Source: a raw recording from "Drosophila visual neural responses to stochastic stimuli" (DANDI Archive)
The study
The authors altered ion channel expression in single cell types of the fly motion-detection circuit, to ask how the timing of excitatory and inhibitory inputs relates to the speed tuning of the direction-selective T4 (light-edge) and T5 (dark-edge) cells. CT1 is an inhibitory amacrine cell that provides input to T4.

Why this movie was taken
It is one of many recordings of CT1 in control flies and in flies with RNAi against the calcium channel cacophony. This is a living female control fly (CT1_GC6f, no manipulation listed), imaged by two-photon microscopy (930 nm) in the optic lobe. One grey panel shows GCaMP6f fluorescence in CT1, brighter as calcium rises. The session used visual stimuli, but what was shown during this clip is not stored. Horizontal stripes or uniform flicker are probably stray stimulus light. The clip is an excerpt (raw frames 1087-1866 of 11577), 4 raw frames averaged per frame: 195 frames, about 0.31 s apart, 0 to 59.69 s, assuming 13 Hz (a series header says 3 Hz, taken to be an error). Already motion-corrected, so black margins and jumps may appear; 1 px smoothing, fixed contrast, gamma 0.9, enlarged 2x. No bleaching correction. Scale not recorded; the picture may be rotated or mirrored. Structures are not labelled.

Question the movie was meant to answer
How does calcium in CT1 of a control fly change over time during a visual stimulation session, and where in the field?

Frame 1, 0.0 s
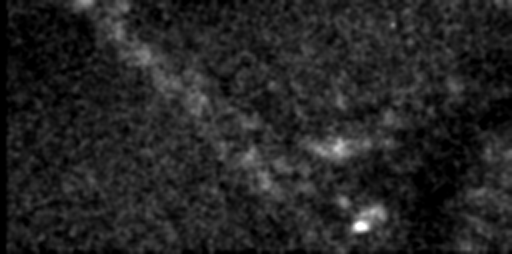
CT1 is a single wide-field amacrine cell per optic lobe, and from other work it is known to be GABAergic and to put a small terminal in nearly every column of two layers: M10 of the medulla, where T4 dendrites lie, and layer 1 of the lobula, where T5 dendrites lie. Thin neurites isolate these terminals electrically, so each acts as a local unit, responding mainly to light increments in M10 and to decrements in the lobula. Depolarization opens voltage-gated calcium channels, including cacophony, and calcium entry promotes GABA release, which shapes the inhibition of T4 and T5. This control fly shows that calcium signal with the channel intact.

Here, GCaMP6f reports low, uneven calcium. A long, patchy oblique strip is probably a row of M10 terminals cut in cross-section, its beads roughly matching single columns. A shorter, brighter strip at an angle to it may be the lobula layer, though neither is labelled. The brightest compact spot, near where the strips would converge, could be a connecting neurite or a thick process; its brightness may reflect more indicator or more membrane rather than more calcium. One frame cannot separate rest from a visual response, so this serves as the baseline.

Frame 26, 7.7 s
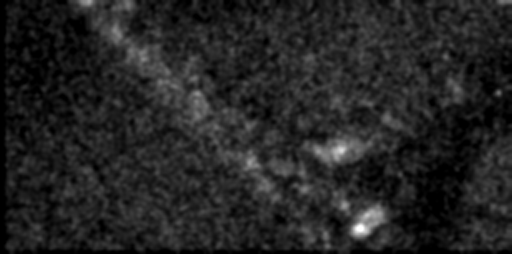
CT1 shows a dip and recovery of GCaMP6f signal confined mostly to one part of the arbor, with little net change. The presumed lobula strip and the compact process near it are dimmer together from about 1 to 4 s, brighten by 5 to 6.5 s, then ease slightly. The presumed M10 row stays weak and patchy, with no clear matching change or wave along it.

If this is calcium, a few seconds of reduced entry followed by renewed depolarization would fit, since GCaMP6f can follow changes on that scale, and GABA release onto T5 would probably fall and rise with it. I would not favour that yet. The compact process resolves into two spots as it brightens, and the alignment margins differ between the dim and bright periods, so the brain probably moved and carried these thin structures out of and back into focus. A steady M10 row beside a changing lobula could also reflect local tilt rather than independent terminal activity.

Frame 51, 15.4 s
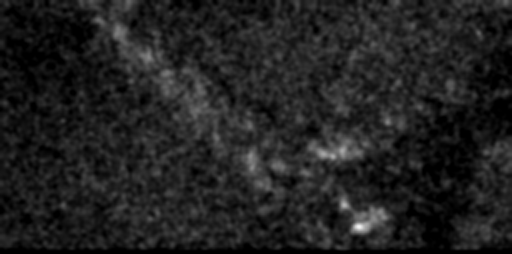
CT1's lobula-side signal falls and rises again, while the presumed M10 row follows a course of its own. The presumed lobula strip and the compact process dim by 9 to 10 s, are brightest around 12 to 14 s, then fade by 15.4 s. The M10 row is clearest near 9 s, but has already weakened by 10.5 to 11.5 s, while the lobula side is still dim. It recovers only briefly near 13 s and stays weak to the end.

Opposite changes are what CT1's ON-type medulla and OFF-type lobula terminals could produce under slow light changes, with GABA release shifting between T4 and T5 pathways, but the two layers do not trade off here. Brain movement explains more. A small neighbouring spot sharpens at 10.2 and 15.4 s, just when one half of the process fades, and nearby background tissue brightens during the lobula peak. The alignment margin shifts with these states too, so the focal plane is probably alternating between two depths. The two peaks are about 7 s apart, which could reflect repeated body movements or a stimulus cycle, so a calcium contribution remains possible but unproven.

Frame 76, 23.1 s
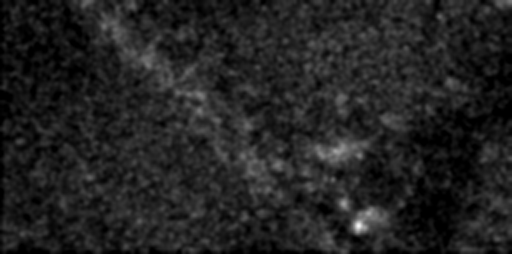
CT1's lobula-side signal goes through a third cycle, again ending with little net change. The presumed lobula strip and the compact process stay mostly dim to about 17.8 s, brighten by 19.1 s, peak near 20.6 s and are low again by 23.1 s. Peaks now fall roughly 7 to 8 s apart, regular enough to suggest a repeated stimulus or a rhythmic body movement. No stripes or flicker of stimulus light are evident so far, which leans toward the body.

A calcium reading would be slow, repeated depolarization of lobula terminals, with GABA release onto T5 probably following. The presumed M10 row is clearest at 16.3 to 17.8 s and weaker afterwards, and it does not recover as the lobula side dims by 23.1 s, so the two layers show no fixed relation. Movement still fits better, because one half of the process dims strongly while the other persists, and the alignment margins shift with the cycle. At 21.8 s the small neighbouring spot appears alongside both bright halves, so the earlier "two depths" is better read as gradual drift through focus, with a calcium component possibly superimposed.

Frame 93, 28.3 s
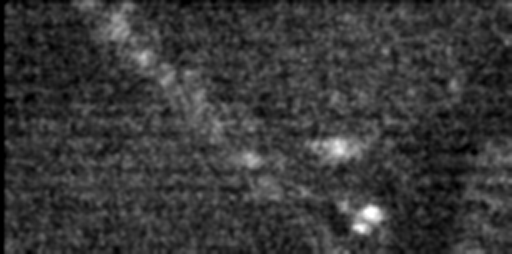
CT1's lobula side stays low for nearly five seconds, then brightens abruptly at 28.0 s, beginning a fourth cycle about 7 to 8 s after the last peak. The presumed lobula strip brightens mainly at its centre, and the dimmer half of the compact process becomes the brighter one. Such a rise within a third of a second is possible for GCaMP6f if lobula terminals depolarize and calcium channels open, which would probably raise GABA release onto T5.

Stray light, probably from the visual stimulus, appears for the first time just afterwards: at 28.3 s fine stripes cover the field and the background is nearly twice as bright. The strip was already bright at 28.0 s, when that light had barely begun, and three earlier cycles ran without it, so the light is unlikely to drive the rhythm. CT1's lobula terminals are also reported to respond positively to OFF and to lose signal at light increments (PMC8371135), the wrong sign for this rise. Movement remains the stronger explanation, because the alignment margin shifts and the small neighbouring spot fades as the process brightens.

The presumed M10 row becomes clearer and more beaded at 28.3 s, about a third above its level just before. ON-type medulla terminals could respond to light onset in this way, but the same focal shift could reveal these beads, and the row was as clear near 9 s without any such light.

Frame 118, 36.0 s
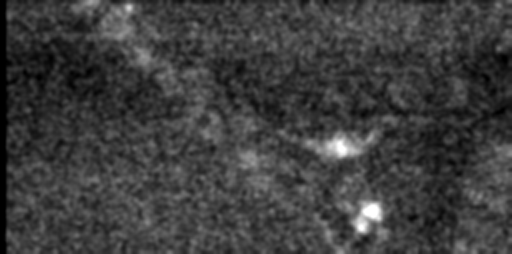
CT1's lobula-side signal completes its fourth cycle and starts a fifth. The presumed lobula strip and compact process peak near 29.5 s, drop by 30.8 s, stay low through 34.8 s and are bright again at 36.0 s, about 6.5 s after the last peak. If this is calcium, lobula terminals would be depolarizing briefly and then resting for several seconds, with GABA release onto T5 probably following; the fall is not too fast for GCaMP6f.

Movement still explains more. The same thin side arm of the strip appears at 29.5 and 36.0 s, and both times the image is shifted the same way. Between these peaks, at 34.8 s, one half of the process blurs while the other half and the small neighbouring spot stay sharp.

The stimulus light stays on throughout. Its fine stripes give way near 33 s to broad patches that change from frame to frame, as if one stimulus were replaced by another. The lobula side falls while the stripes continue and rises again two seconds after the patches begin, so neither light pattern accounts for the cycle. The presumed M10 row stays clear until 29.5 s and has dropped by about a quarter at 29.8 s although the light remains. A transient ON response to light onset would do that, but the row loses its beads as the lobula side dims and partly regains them at 36.0 s, so a shift of focus is at least as likely.

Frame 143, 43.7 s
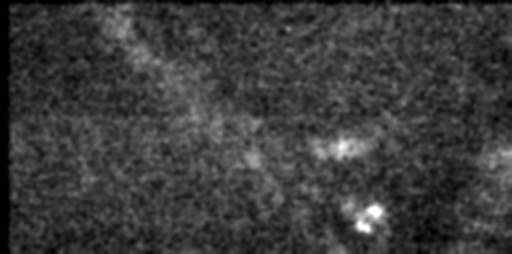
CT1's lobula side finishes its fifth cycle and enters a sixth with the same rhythm. The presumed lobula strip and compact process are still bright at 37.2 s, fall by 38.5 s, stay low through 41.2 s, then jump by 42.5 s, about 6.5 s after the last rise, and the strip has eased by 43.7 s. If this is calcium, lobula terminals would be depolarizing repeatedly, with GABA release onto T5 probably following.

The strongest evidence for movement so far is that the anatomy repeats with the brightness. The side arm and dominant half of the process return at 42.5 s as at 36.0 s. At 43.7 s, as at 37.2 s, the two halves separate, the small neighbouring spot appears beside them and the image is shifted the same way. The brain is probably retracing one path through focus, perhaps driven by rhythmic body movement.

Stripes span the trough and the new rise, whereas earlier they came with a peak, so stray light is not locked to this cycle. The M10 row shows no clear response of its own.

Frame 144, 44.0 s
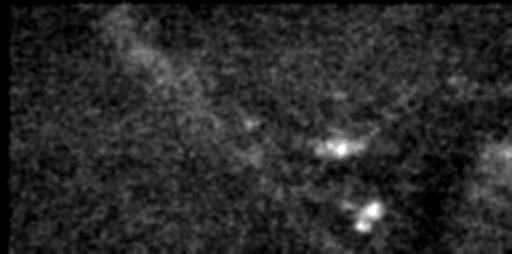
CT1 shows no clear calcium change over this third of a second, and its lobula side stays in the bright phase of the sixth cycle. The presumed lobula strip holds its brightness and the compact process remains two bright halves, while the tissue around them darkens across the whole field. A drop shared by cell-free background is best explained by stray stimulus light going off, not by calcium leaving CT1. Because the strip does not fall with that background, its signal comes mostly from GCaMP6f, though this does not separate calcium from focus.

The strip's thin side arm is visible again and the two halves look more joined, so the plane has probably shifted slightly, or noise and lower background have changed the outlines. The strip's easing at 43.7 s now looks like flicker more than the start of a fall. The presumed M10 row stays diffuse, with no sign that its terminals responded to the light change.

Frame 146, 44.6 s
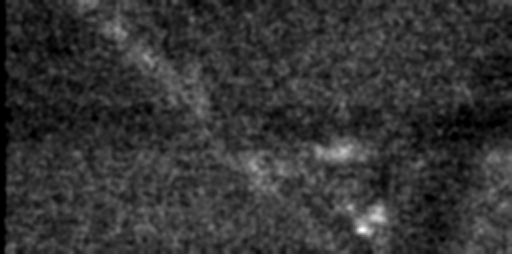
CT1's lobula side leaves the bright phase of its sixth cycle. The presumed lobula strip loses much of its signal within about a third of a second of 44.0 s and stays dim at 44.6 s, without its thin side arm. If this is calcium, lobula terminals are repolarizing and calcium is being cleared, probably lowering GABA release onto T5. GCaMP6f can decay nearly this fast, so speed alone does not exclude it.

The compact process argues for movement: one half fades while the other stays bright and the small neighbouring spot sharpens, as the image shifts. The presumed M10 row also becomes a narrower line with its end nearest the lobula clearer, as expected if a different depth enters focus. Stray light returns in bands, but added light cannot cause the strip's loss.

The easing at 43.7 s, which I called flicker, was probably a brief excursion along this same focal path.

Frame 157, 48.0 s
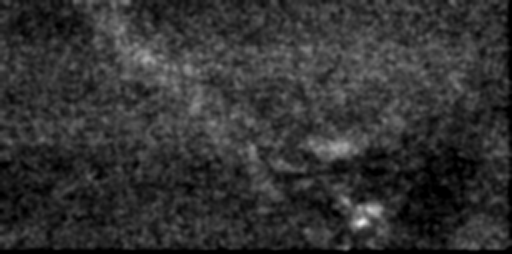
CT1's lobula side stays in the low phase of its sixth cycle, as in earlier troughs lasting several seconds. The presumed lobula strip remains short and dim, without its side arm, and its small fluctuations, including a brief rise at 46.2 s, are not sustained. If this signal tracks calcium, the lobula terminals are near their resting level, where calcium entry roughly balances extrusion and GABA release onto T5 is probably low.

The compact process again argues for movement within this trough. One half dims at 45.2 s, both are similarly bright at 46.2 s, then the first is weaker again, while the small neighbouring spot stays visible with varying sharpness. The alignment margin moves toward its bright-phase side at 46.2 s, with the strip's brief rise, and reaches the opposite side by 47.7 s while the strip is dim, as in most earlier troughs. The position of the tissue and the brightness of the lobula side therefore keep changing together, as they would if brain movement carried these structures in and out of focus.

The presumed M10 row alternates between a narrow line and a diffuse band as stray light passes, with no clear response of its own.

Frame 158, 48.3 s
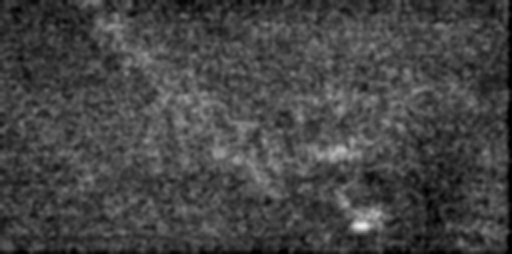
CT1 shows no clear calcium change over this third of a second, and its lobula side remains in the low phase, now nearly 6 s after the last rise. The presumed lobula strip stays short and lacks its side arm. Its slightly thinner, more broken outline is within the flicker seen through this trough, so the terminals give no sign of renewed depolarization or, by inference, of a change in GABA release onto T5.

Within the compact process, one half stays bright while the other weakens, and the small neighbouring spot softens. Such unequal changes in adjoining pieces suit a slight focal shift or noise better than a calcium change shared through the process.

The dark band across the lower tissue fills in, including areas between CT1's structures, so stray light is the likely source. The presumed M10 row loses contrast where it was clearest against that uneven background, which does not indicate falling calcium in its terminals.

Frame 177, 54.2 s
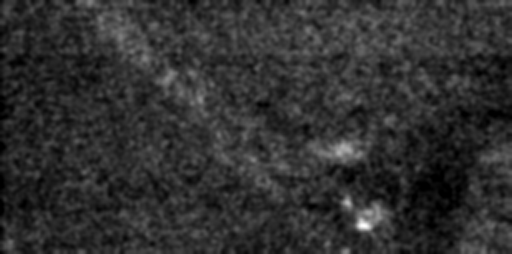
CT1's lobula side runs through a seventh cycle and returns to its low phase. The presumed lobula strip and compact process brighten by 49.2 s, about 6.7 s after the last rise. They peak near 50 s, stay fairly bright to 52.0 s and are weak from 52.3 s. The stray light changes from shifting patches to fine stripes at 48.6 s, about when the rise starts, but its level is not higher, so it cannot add this brightness. Earlier cycles rose at other points in the light sequence, so the coincidence may be chance. If this is calcium, lobula terminals depolarize for three to three and a half seconds and then recover, with GABA release onto T5 probably following.

The order of states favours movement. The process shows two similar halves at 49.2 s, one half somewhat stronger around the peak and again near 51.7 s, then by 52.3 s the other half with the small neighbouring spot. That is what passing through focus and back would give, and the alignment shift comes and goes with it.

The presumed M10 row becomes beaded in the bright phase, with one sharp spot near its lobula end at 49.8 to 50.8 s, then a narrow, fainter line at 52.3 s. The row and the lobula side therefore rise together here rather than in opposition, but focus could produce that too.

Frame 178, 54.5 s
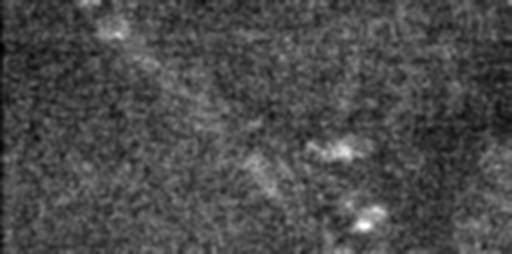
CT1's lobula side shows no clear calcium rise over this third of a second and remains in its low phase, about 5.3 s after the last rise. The presumed lobula strip looks brighter and gains a beaded extension toward the M10 row, but stray light nearly doubles the background at the same moment, and above that background the strip's overall signal is almost unchanged. If the extension is calcium, only a few terminals at that end are depolarizing; a slight shift of focus could equally reveal them.

The dark tissue beside the lobula fills in where no CT1 structure is evident, as stray light would do, but added light alone does not explain the changes in shape. The weaker half of the compact process looks sharper while the small neighbouring spot fades, and the presumed M10 row becomes clearer at both ends but stays faint between them. Local M10 activity could do that, but a change in depth or tilt is more likely.

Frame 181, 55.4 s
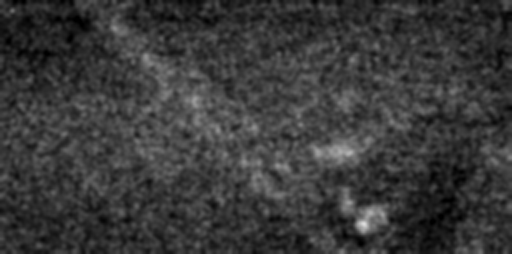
CT1's lobula side does not begin an eighth cycle here. The presumed lobula strip keeps its beaded extension at 54.8 s, has only a small bright centre at 55.1 s and is a softer, dimmer patch at 55.4 s, about 6.2 s after the last rise. The extension was therefore brief. If it was calcium, a few terminals depolarized briefly and recovered, with little sustained effect on GABA release onto T5.

The small spot beside the compact process is sharp at 54.8 and 55.1 s, then at 55.4 s looks drawn out toward the process, while the halves of the process weaken and blur. That suits a slight change of depth, perhaps revealing a short connecting neurite. Stray light flickers strongly in bands across the tissue during this second, which adds to the apparent dimming and brightening.

The presumed M10 row goes from beaded to broad and diffuse, with no clear wave of terminal activity along it.

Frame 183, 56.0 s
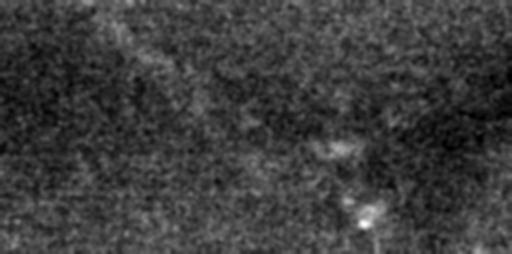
CT1's lobula side is still in its low phase at 56.0 s, about 6.8 s after the seventh rise began, so the eighth cycle is now due but has not clearly started. The presumed lobula strip regains a bright centre at 55.7 s and loses it again by 56.0 s, with no side arm. If this is calcium, a few terminals depolarized too briefly to suggest a lasting change in GABA release onto T5.

The compact process also changes unevenly. Both halves sharpen at 55.7 s, then one becomes a tight bright point while the other blurs. The small neighbouring spot, drawn out toward the process until 55.7 s, rounds up and separates. Small focal shifts explain this better than calcium shared through the process. Surrounding tissue is darker at 55.7 s, so stray light did not cause that sharpening.

The presumed M10 row fades near its lobula end as its far part narrows, more like a tilt or depth change than a travelling response.

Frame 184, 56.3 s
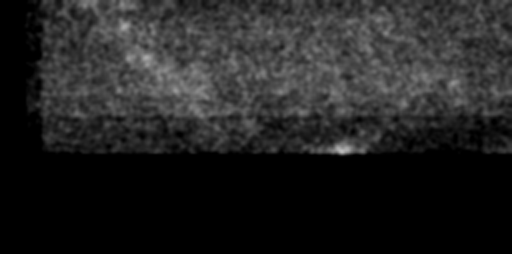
CT1's calcium cannot be followed across the whole arbor here, because about 40% of the picture, including the tissue beyond the lobula strip, is missing after an unusually large alignment shift. Two causes are possible. The fly's brain may have jerked, as in a struggle or a feeding-muscle contraction, though the body is not in view. Alternatively, motion correction may have misplaced the tissue, perhaps misled by the strong bands of stray light that flicker across the field at this time.

The presumed M10 row and the remaining lobula strip lie close to where they were at 56.0 s, but that does not decide between the two, since alignment would restore their places in either case. The shift is far larger than in any earlier cycle and appears within a third of a second, which makes an alignment slip at least as likely as real displacement. It should not be counted as part of the slow rhythm.

The compact process and its small neighbouring spot lie in the missing region, so their disappearance is not a calcium drop. The strip keeps a bright centre but is cut at the edge, and averaging with missing data may dim it, so whether the eighth cycle has begun cannot be judged. The M10 row looks broader and more beaded, but surrounding tissue brightens too, so stray light explains this better than terminal depolarization.

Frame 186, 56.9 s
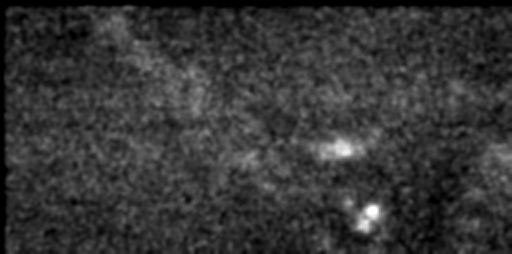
CT1's whole lobula side comes back into view within about 0.6 s. The presumed lobula strip, the compact process and its small neighbouring spot reappear in their usual arrangement, so their loss at 56.3 s was missing picture rather than a calcium drop. So quick and complete a return fits a brief slip of the alignment, though a short struggle or muscle contraction could also do it.

The process is dim at 56.6 s only as part of a uniformly darkened region, where averaging still includes missing tissue, so its brightening by 56.9 s cannot be read as calcium entry. The strip is brighter and longer than at 56.0 s, with a faint hint of its side arm. That may begin the overdue eighth cycle, about 7.7 s after the last rise, with lobula terminals depolarizing if it is calcium. Yet the two separate halves plus the small spot match earlier transitional focal states, and the smaller alignment shift has moved to the side seen in earlier bright phases, so a depth change is at least as likely.

The presumed M10 row goes from a narrow line to a faint, broad band, with no clear response.

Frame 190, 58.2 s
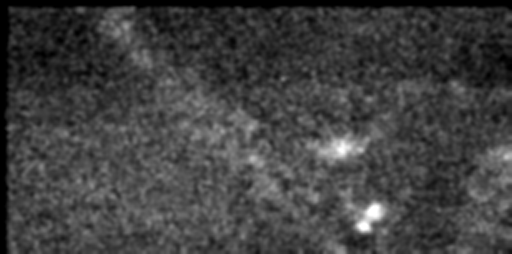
CT1's lobula side holds its brighter state for the whole 1.3 s, so the rise at 56.9 s, which I left open, is probably the start of the eighth cycle, about 7.7 s after the seventh. The presumed lobula strip stays bright and its side arm is faintly visible, clearest around 57.5 to 57.8 s. Surrounding tissue darkens sharply at 57.8 s while the strip and compact process remain bright, so stray light is not sustaining them. If this is calcium, lobula terminals are staying depolarized, with calcium entry and probably GABA release onto T5 above their trough level.

Movement still accounts for more. The weaker half of the process sharpens as the small neighbouring spot blurs away, the same exchange seen entering earlier bright phases, and the alignment shift stays on the same side as in those phases.

The presumed M10 row becomes more continuous, with a persistent bead near its lobula end. The row and the lobula side again brighten together, though a depth change could reveal the same beads.

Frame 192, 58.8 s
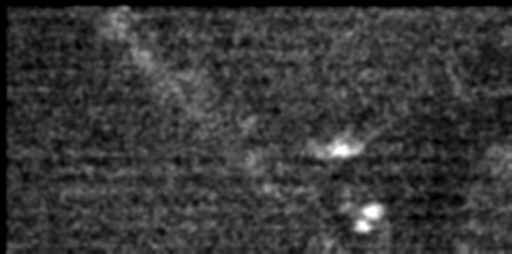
CT1's lobula side stays in the bright phase of its eighth cycle, now about 2 s long and so still shorter than the three to three and a half seconds of the seventh. The presumed lobula strip dips slightly at 58.5 s, then has a sharper, bright centre at 58.8 s, with its side arm more distinct than at 58.2 s. If this is calcium, lobula terminals remain depolarized, probably keeping GABA release onto T5 raised.

Stray light cannot sustain this, because the broad glow across the tissue beside and below the M10 row gives way to fine stripes while the strip and both halves of the compact process stay bright. The side arm's sharper outline, with another fine thread appearing faintly in the tissue beyond the strip, fits a small depth change better than new calcium entry.

The presumed M10 row narrows at 58.5 s, then breaks up toward the lobula while its far part stays visible. Its bead near the lobula also softens, so calling it persistent was too strong; part of the row's earlier continuity was probably stray light.

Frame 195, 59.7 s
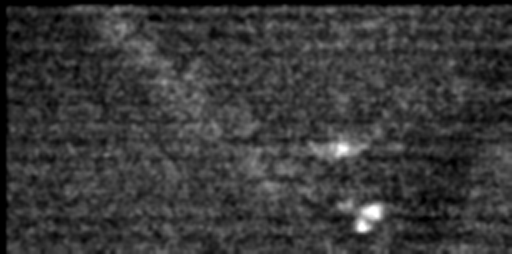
CT1's lobula side remains in the bright phase of its eighth cycle when the clip ends, about 2.8 s after the rise, with only a slight easing. The presumed lobula strip softens at 59.1 s and its side arm becomes indistinct. By 59.4 s it has a bright centre with fainter flanks, which lasts to 59.7 s, still well above its trough level. A dip of this size at 58.5 s was recovered, so this need not be the start of a fall. If the signal is calcium, most lobula terminals are still depolarized and GABA release onto T5 would probably be little changed.

The compact process keeps both halves bright, and the small neighbouring spot becomes clearer beside them by 59.7 s, as in transitional states of earlier cycles. Focal drift therefore still explains this best. The presumed M10 row becomes diffuse; its bead near the lobula is sharp only at 59.1 s, giving no sustained terminal response.

Across the clip, the roughly 7 s rhythm is clear on the lobula side. It was running before any stimulus light appeared and follows the shift of the tissue, so it is more likely movement than a visual response, but a calcium part cannot be excluded without the stimulus record or a calcium-independent marker.

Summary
CT1 is a wide-field amacrine cell. From other work, it is GABAergic, with one terminal per column in medulla M10 and lobula layer 1, presynaptic to T4 and T5 (PMC6338461), and its terminals act nearly independently. Depolarization opens calcium channels such as cacophony, and calcium entry promotes GABA release; GCaMP6f reports that calcium.

In this control fly, the presumed lobula strip and nearby compact process brightened about eight times, near 6, 13, 20.6, 29.5, 36, 42.5, 50 and 58 s, mostly for three to four seconds, with dim phases between. Stimulus light first appeared at about 28.2 s and stayed on, alternating roughly every 5 s between fine stripes and shifting patches. Three full cycles came before it, and later cycles rose at different points in its sequence. Strip brightness closely followed the sideways shift of the tissue, and the strip's side arm, the two halves of the process and a small neighbouring spot changed in recurring arrangements, so the brain was probably moving through focus. The presumed M10 row stayed faint and patchy, with no fixed relation to the lobula side at first and a weak tendency to brighten with it later. Part of the picture was lost for about 0.6 s at 56.3 s, through either a brain jerk or an alignment slip. Any calcium rhythm lies beneath this movement.

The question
The movie answers this partly. It shows where and when the GCaMP6f signal changed: mainly in the presumed lobula strip and compact process, every 6 to 9 s. Strip peaks and troughs show no steady trend, though one half of the process became about a quarter dimmer in its bright phases. The strip is bright with its side arm at 36.0 s, dim and short at 48.3 and 56.0 s, and moderately bright at 59.7 s. The M10 row is weak in all of these frames; its one candidate response is a rise of about a third at light onset, gone within 1.5 s. The movie does not show that calcium caused the changes, because the outlines change with brightness. Without stimulus timing, visual responses cannot be identified with confidence, and one control fly says nothing about cacophony's role.

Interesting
1. The roughly 7 s rhythm probably comes from repeated body movement, such as proboscis or gut muscle contractions. It began before the stimulus light, and four other control recordings showed no comparably regular rhythm. I am fairly confident that movement contributes, but unsure of its source. Filming the body, immobilizing the proboscis and co-expressing a calcium-independent red marker would test this.

2. The presumed M10 row brightened as the stimulus light came on at 28.2 s and faded by 29.8 s while the light stayed. ON-type medulla terminals could do this, but the lobula side and the focus changed at the same moment, and similar brightness appeared near 9 s without that light. Confidence is low. Repeated light steps, averaged over many trials with a red reference marker, would separate these.

3. The two halves of the compact process brighten unequally, and the small spot often sharpens as one half fades. They are probably separate neurites, or bends of one, at different depths; independent calcium compartments are possible but less likely. Confidence is moderate for depth. A z-stack with a membrane marker, then fast volumetric calcium imaging, would test it.

